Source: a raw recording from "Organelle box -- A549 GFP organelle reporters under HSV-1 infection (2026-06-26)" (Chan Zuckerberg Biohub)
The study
Live human A549 lung adenocarcinoma cells, each well carrying one GFP-tagged organelle marker, are left uninfected or given mCherry-tagged herpes simplex virus 1 at MOI 3 and imaged on a spinning-disk confocal.

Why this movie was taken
It is one field of many in a systematic collection, not chosen for what it shows. This is infected well C3; for this marker there are 32 infected fields (wells B3, C3) and 9 uninfected fields (well A3). Top left: GFP-tagged SLC3A2, a plasma membrane marker, as the archive's maximum projection, which may not span the cells' whole depth. Top right: label-free phase, one plane. Bottom left: the virus's mCherry, which fills infected cells, one plane. Bottom right: Hoechst (DNA), one plane. Seven frames at 0, 3, 6, 9, 12, 15 and 18 h after virus was added; 0.352 µm per pixel. Cells can move, divide or detach unseen between frames. Fluorescence is shown with gamma 0.7 and fixed contrast, and the brightest parts can saturate. Bleaching, drift and focus are not corrected. Fields of one well may overlap and are not independent replicates.

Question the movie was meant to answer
What, if anything, happens to the plasma membrane marker, cell shape, nuclei and viral mCherry signal over 18 h after virus is added?

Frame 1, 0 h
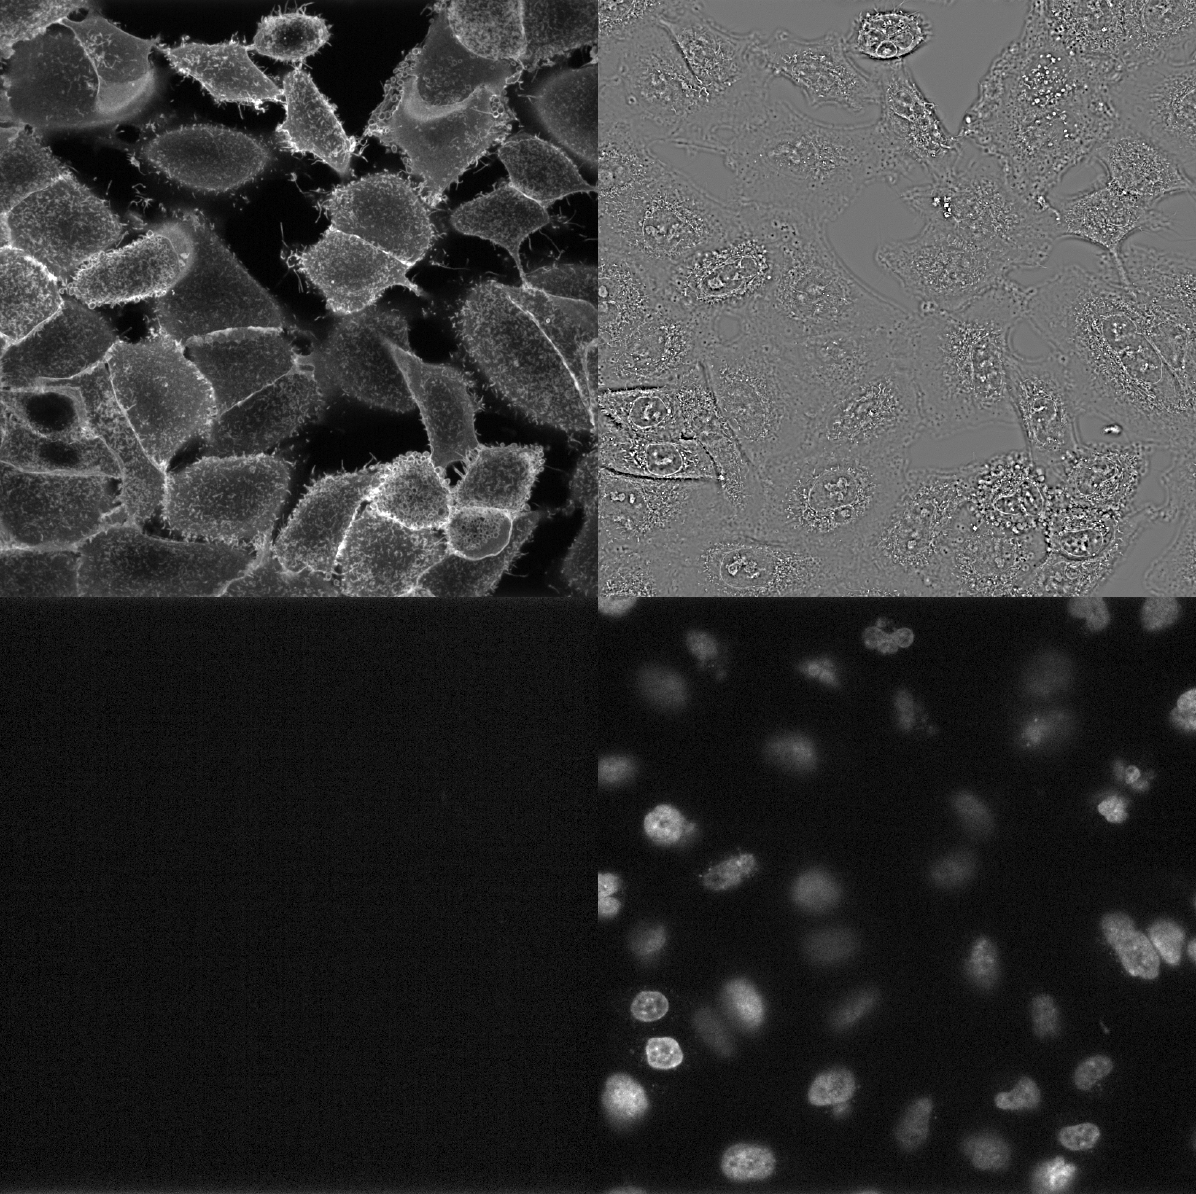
These A549 cells form an adherent, not quite confluent epithelial sheet covering about 85% of the field, and they are still at their pre-expression baseline. SLC3A2 (CD98hc) is the single-pass heavy chain that carries amino-acid transporters such as LAT1 and xCT to the surface and also associates with β1 integrins, so its GFP tag reports both surface membrane and its trafficking. Here it marks thin protrusions at free edges, probably filopodia and retraction fibres, and speckles the cell surface, probably as microvilli. Ring-like blebs already stud the edges of two overlapping flat cells and cover two compact cells, so blebbing at this stage cannot be a late viral effect. Contacts look brighter where two membranes abut. Two compact cells have marker-free centres over their nuclei, so the projection probably passes through their interior and misses their tops.

From other work, HSV-1 fuses with the plasma or endosomal membrane, capsids travel to nuclear pores, and viral genes are expressed in the nucleus while host synthesis is suppressed. The experiment asks how that takeover affects the surface, shape and nucleus. No cell has detectable mCherry, as expected before the reporter accumulates; this does not show which cells have taken up virus. Most cells are spread, with oval nuclei and visible nucleoli. A few already have lobed or fragmented nuclei, including a compact cell with large vacuole-like inclusions, so such defects cannot later be attributed automatically to infection.

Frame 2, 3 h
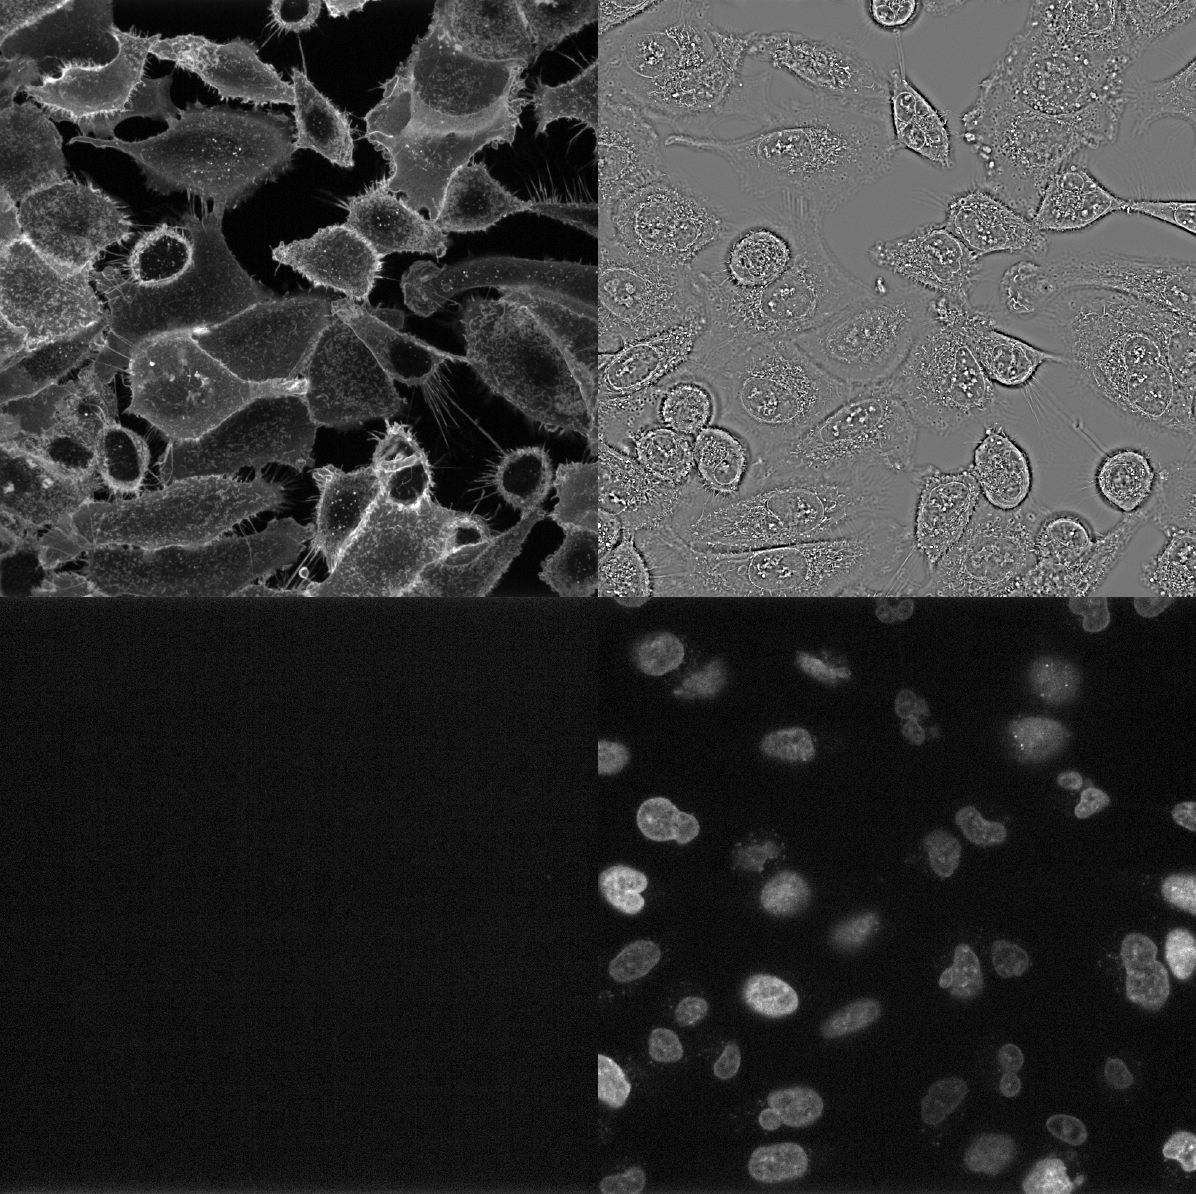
A subset of cells has contracted and loosened its adhesions within three hours. Several are now round and refractile in phase, and long, straight SLC3A2-positive fibres radiate from them across widened gaps. These are probably retraction fibres, membrane tethers left at old adhesion sites as the cell body pulls in. The rounded cells mostly have intact, compact interphase nuclei rather than condensed chromosomes, so mitosis does not explain them. Their marker rings with dark interiors fit tall cells cut through the middle, not lost surface protein. Other cells stay spread, so the sheet still covers about 85% of the field, and some have become elongated or tailed, suggesting migration.

Several cells now show bright SLC3A2 puncta over the cell body, possibly endosomes carrying internalised marker, though surface clusters are possible. No mCherry is detectable. Early HSV-1 gene expression can precede visible reporter and alter adhesion, but handling or imaging stress could also cause rounding. Three uninfected fields imaged alike argue against stress: over the same interval their cells spread further and few are rounded, so exposure to virus is the likelier trigger, although a different well could differ in other ways. Nuclei look crisper mainly because focus differs.

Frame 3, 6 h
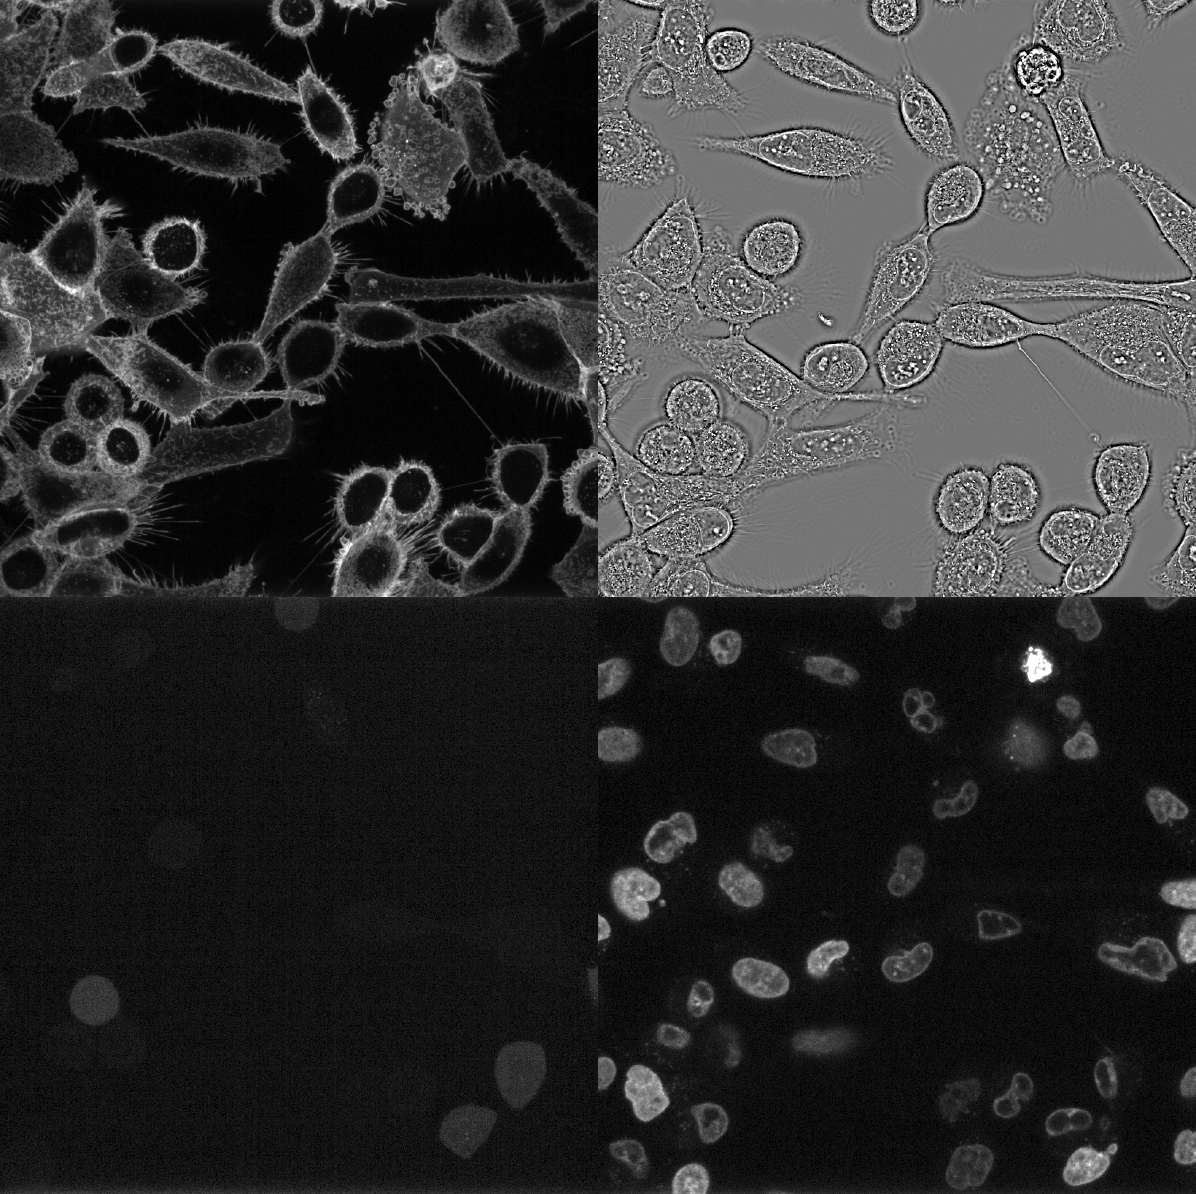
Contraction has spread from a subset to most of the sheet, and viral gene expression is now detectable. Broad, flat cells have become rounded or spindle-shaped, joined by narrow bridges and trailing SLC3A2-positive retraction fibres; cells now cover about 60% of the field, down from 85% at 3 h. Three uninfected fields cover more ground by this time, with few rounded cells and no mCherry, so handling or imaging stress alone is an unlikely cause. The marker still outlines the infected cells about as brightly, so the change is in shape and adhesion rather than evident loss from the surface.

mCherry is clearest in one cell of a rounded trio and two neighbouring rounded cells, with fainter signal in others; about a third of nuclei lie in cells above background. Equally rounded cells remain nearly dark, so rounding does not require a visible reporter; early viral proteins could cause it.

Several nuclei now have a Hoechst rim around a darker interior. In other work, HSV-1 replication compartments push host chromatin to the nuclear edge (PMC6832731), which probably explains this, although replication is not labelled here. One flat cell, where edge blebs were already present earlier, is now covered in ring-like blebs; beside it, a refractile body with intensely condensed, clumped DNA is probably a dying cell, apoptotic or otherwise.

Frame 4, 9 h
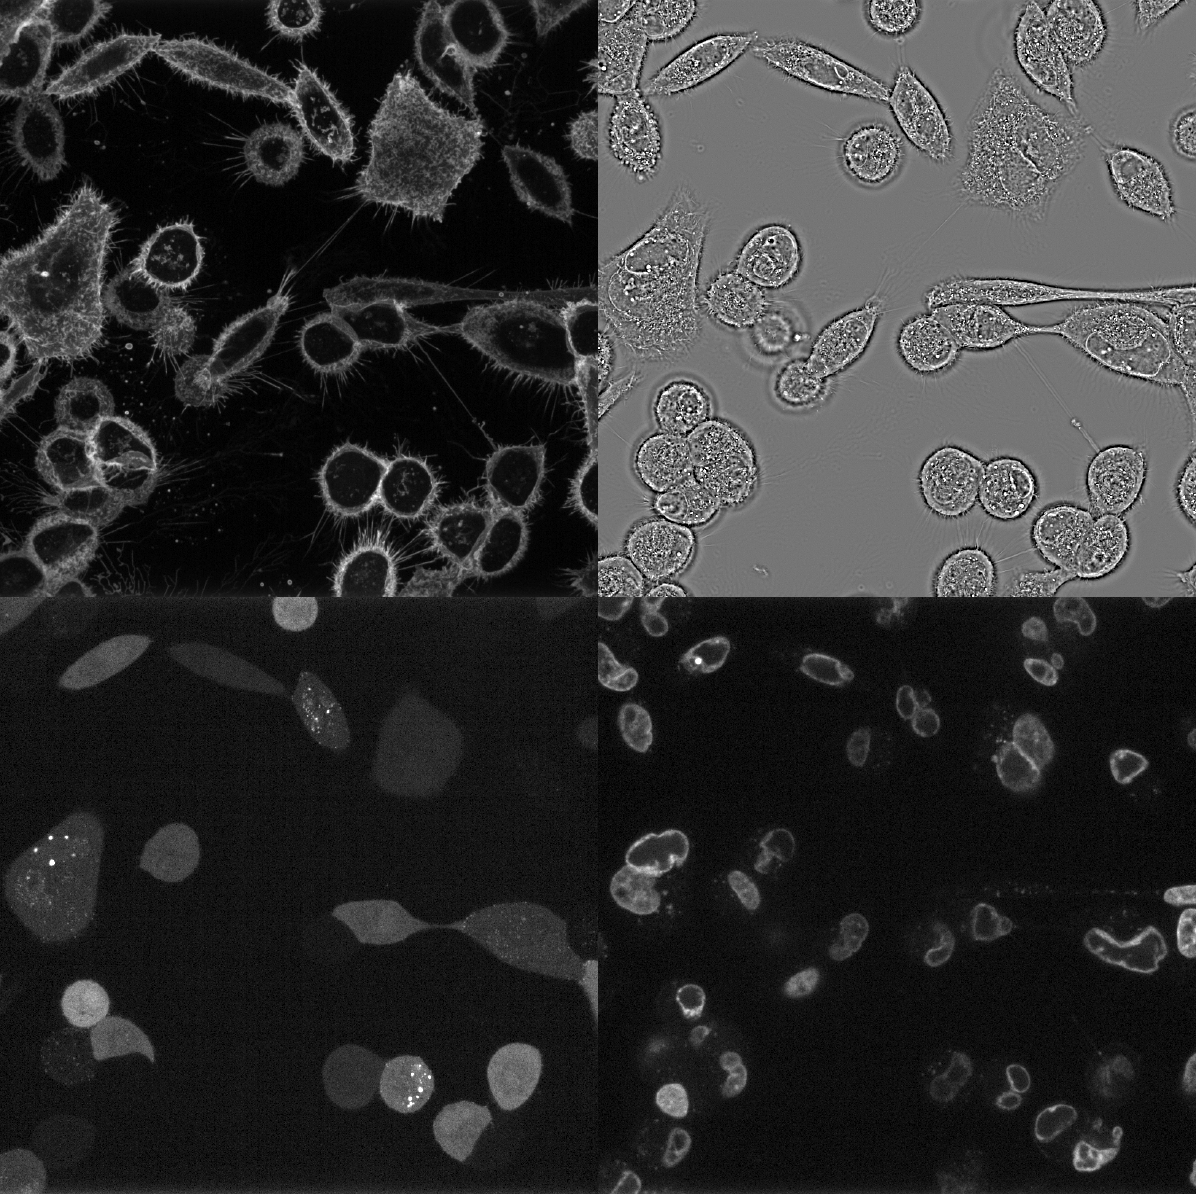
Viral gene expression has broadened sharply: at 6 h mCherry was bright in only a few cells and faint in roughly ten more, and now about two thirds of nuclei lie in positive cells, at very unequal levels. Neighbours in the same cluster range from bright to nearly dark, probably reflecting different viral dose or timing of expression. A few also contain bright mCherry puncta. In the broad cell at the left edge the brightest ones lie within the outline of the upper nucleus, so there nuclear inclusions are likelier than trapped vesicles; elsewhere aggregates or vesicles remain possible.

Marginated chromatin is now common: nearly half of measurable nuclei have a Hoechst rim brighter than their interior, which is consistent with growing replication compartments. The remaining flat cells in the lower cluster have contracted, leaving branched SLC3A2-positive fibres and small rings on the vacated substrate, probably adhesion tethers and shed vesicles. Yet two broad cells, both mCherry-positive, remain spread, so reporter expression does not by itself dictate rounding.

SLC3A2 still outlines the surface, but clumps now appear inside several rounded and spindle cells, possibly endosomal or Golgi-derived membrane. The ring-like blebs are gone from the flat cell beneath the upper pair. If it is the same one, it has recovered, but it now shows two nuclei where one was visible, so identity is uncertain. The condensed body beside it has left the field or focal plane.

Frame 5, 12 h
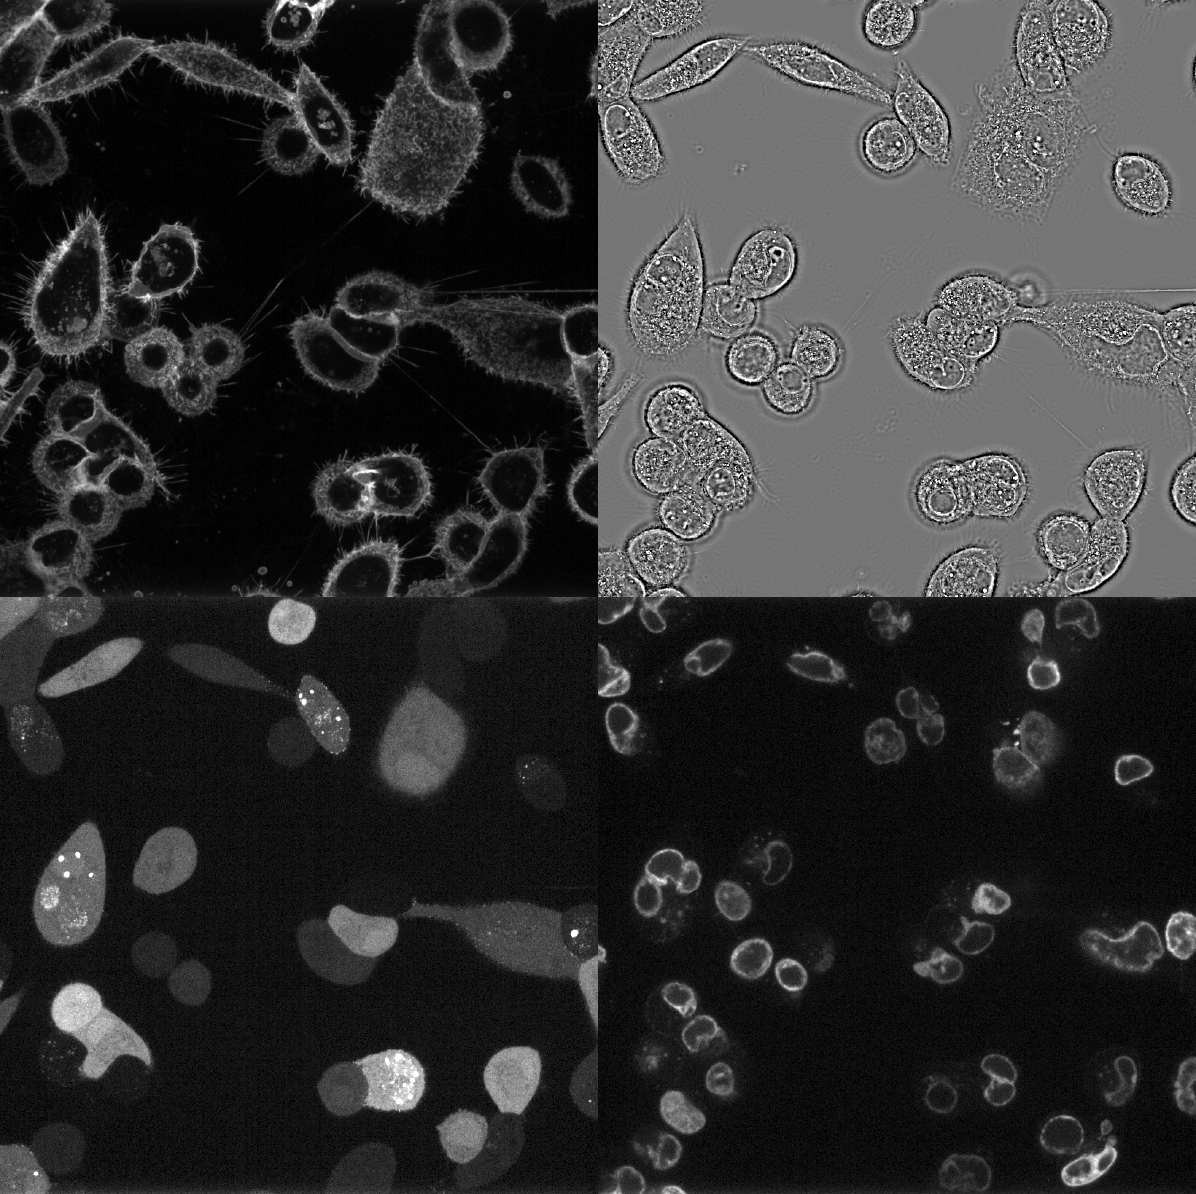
Late infection is now near-universal in expression but still asynchronous: about nine in ten nuclei lie in mCherry-positive cells. Cells dark at 9 h, including several rounded ones, now contain faint mCherry, while earlier expressors have brightened. The broad, flat cell beneath the upper pair has brightened clearly, also over its nuclei, yet stays spread. Conversely, a long, thin cell with almost no mCherry has pulled in to join a cluster, leaving a straight SLC3A2-positive tether. Reporter level and contraction therefore remain uncoupled.

The large cell at the left edge has finally contracted from a broad sheet into a teardrop. Its brightest mCherry puncta again lie over its Hoechst-rimmed nuclei, and one nucleus is largely filled by a round mCherry body, so nuclear inclusions are probable. A granular mCherry patch beside the nuclei coincides with an SLC3A2 clump, perhaps a shared membrane compartment.

Internal SLC3A2 clumps are larger in several cells, and some now look hollow, as membrane-bound vacuoles would, possibly because infection disturbs endosomal or Golgi traffic. The surface stays outlined but has begun to dim: in five cells tracked from 9 h that kept much of their shape, the rim signal is about 13–27% lower. Most nuclei show marginated chromatin, consistent with continued replication.

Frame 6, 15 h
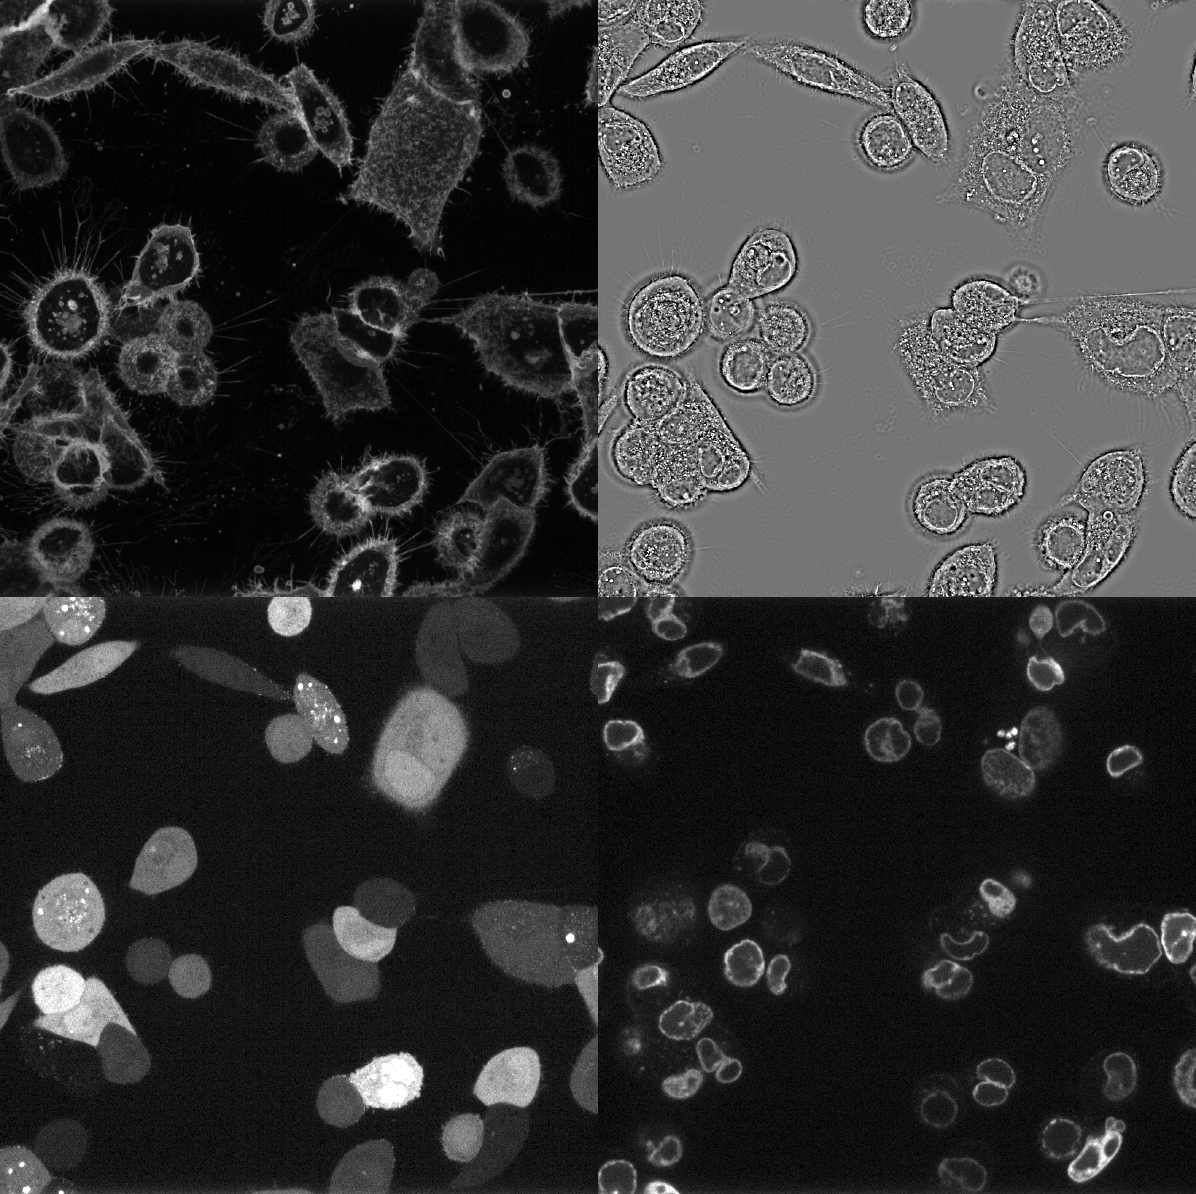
Infection is now mainly intensifying within cells, while contraction runs in both directions. The teardrop cell has rounded up, leaving long SLC3A2-positive retraction fibres around it. Its mCherry is brighter, and its Hoechst rims have given way to a diffuse, patchy signal, perhaps because rounding lifted its nuclei out of the plane; chromatin breakdown is not established. In contrast, the dim lower cell of the central trio has flattened again into a polygon, and the broad cell beneath the upper pair has extended a pointed protrusion while brightening. Some infected cells therefore can still rebuild adhesions, so rounding is neither irreversible nor a sign of death. Beside that broad cell's nuclei, small Hoechst specks present earlier have become compact, intensely stained bodies, refractile in phase; they may be engulfed remains of a dead cell or stray chromatin.

SLC3A2 still outlines the cells, though slightly more dimly than at 12 h, and more have discrete round internal bodies, several of them hollow rings, probably enlarged endosomes or other membrane compartments. Marginated chromatin persists, as expected if replication compartments remain. Two rounded cells in the compact foursome still lack clear mCherry, as they did at 12 h, although nearly all other cells now express it.

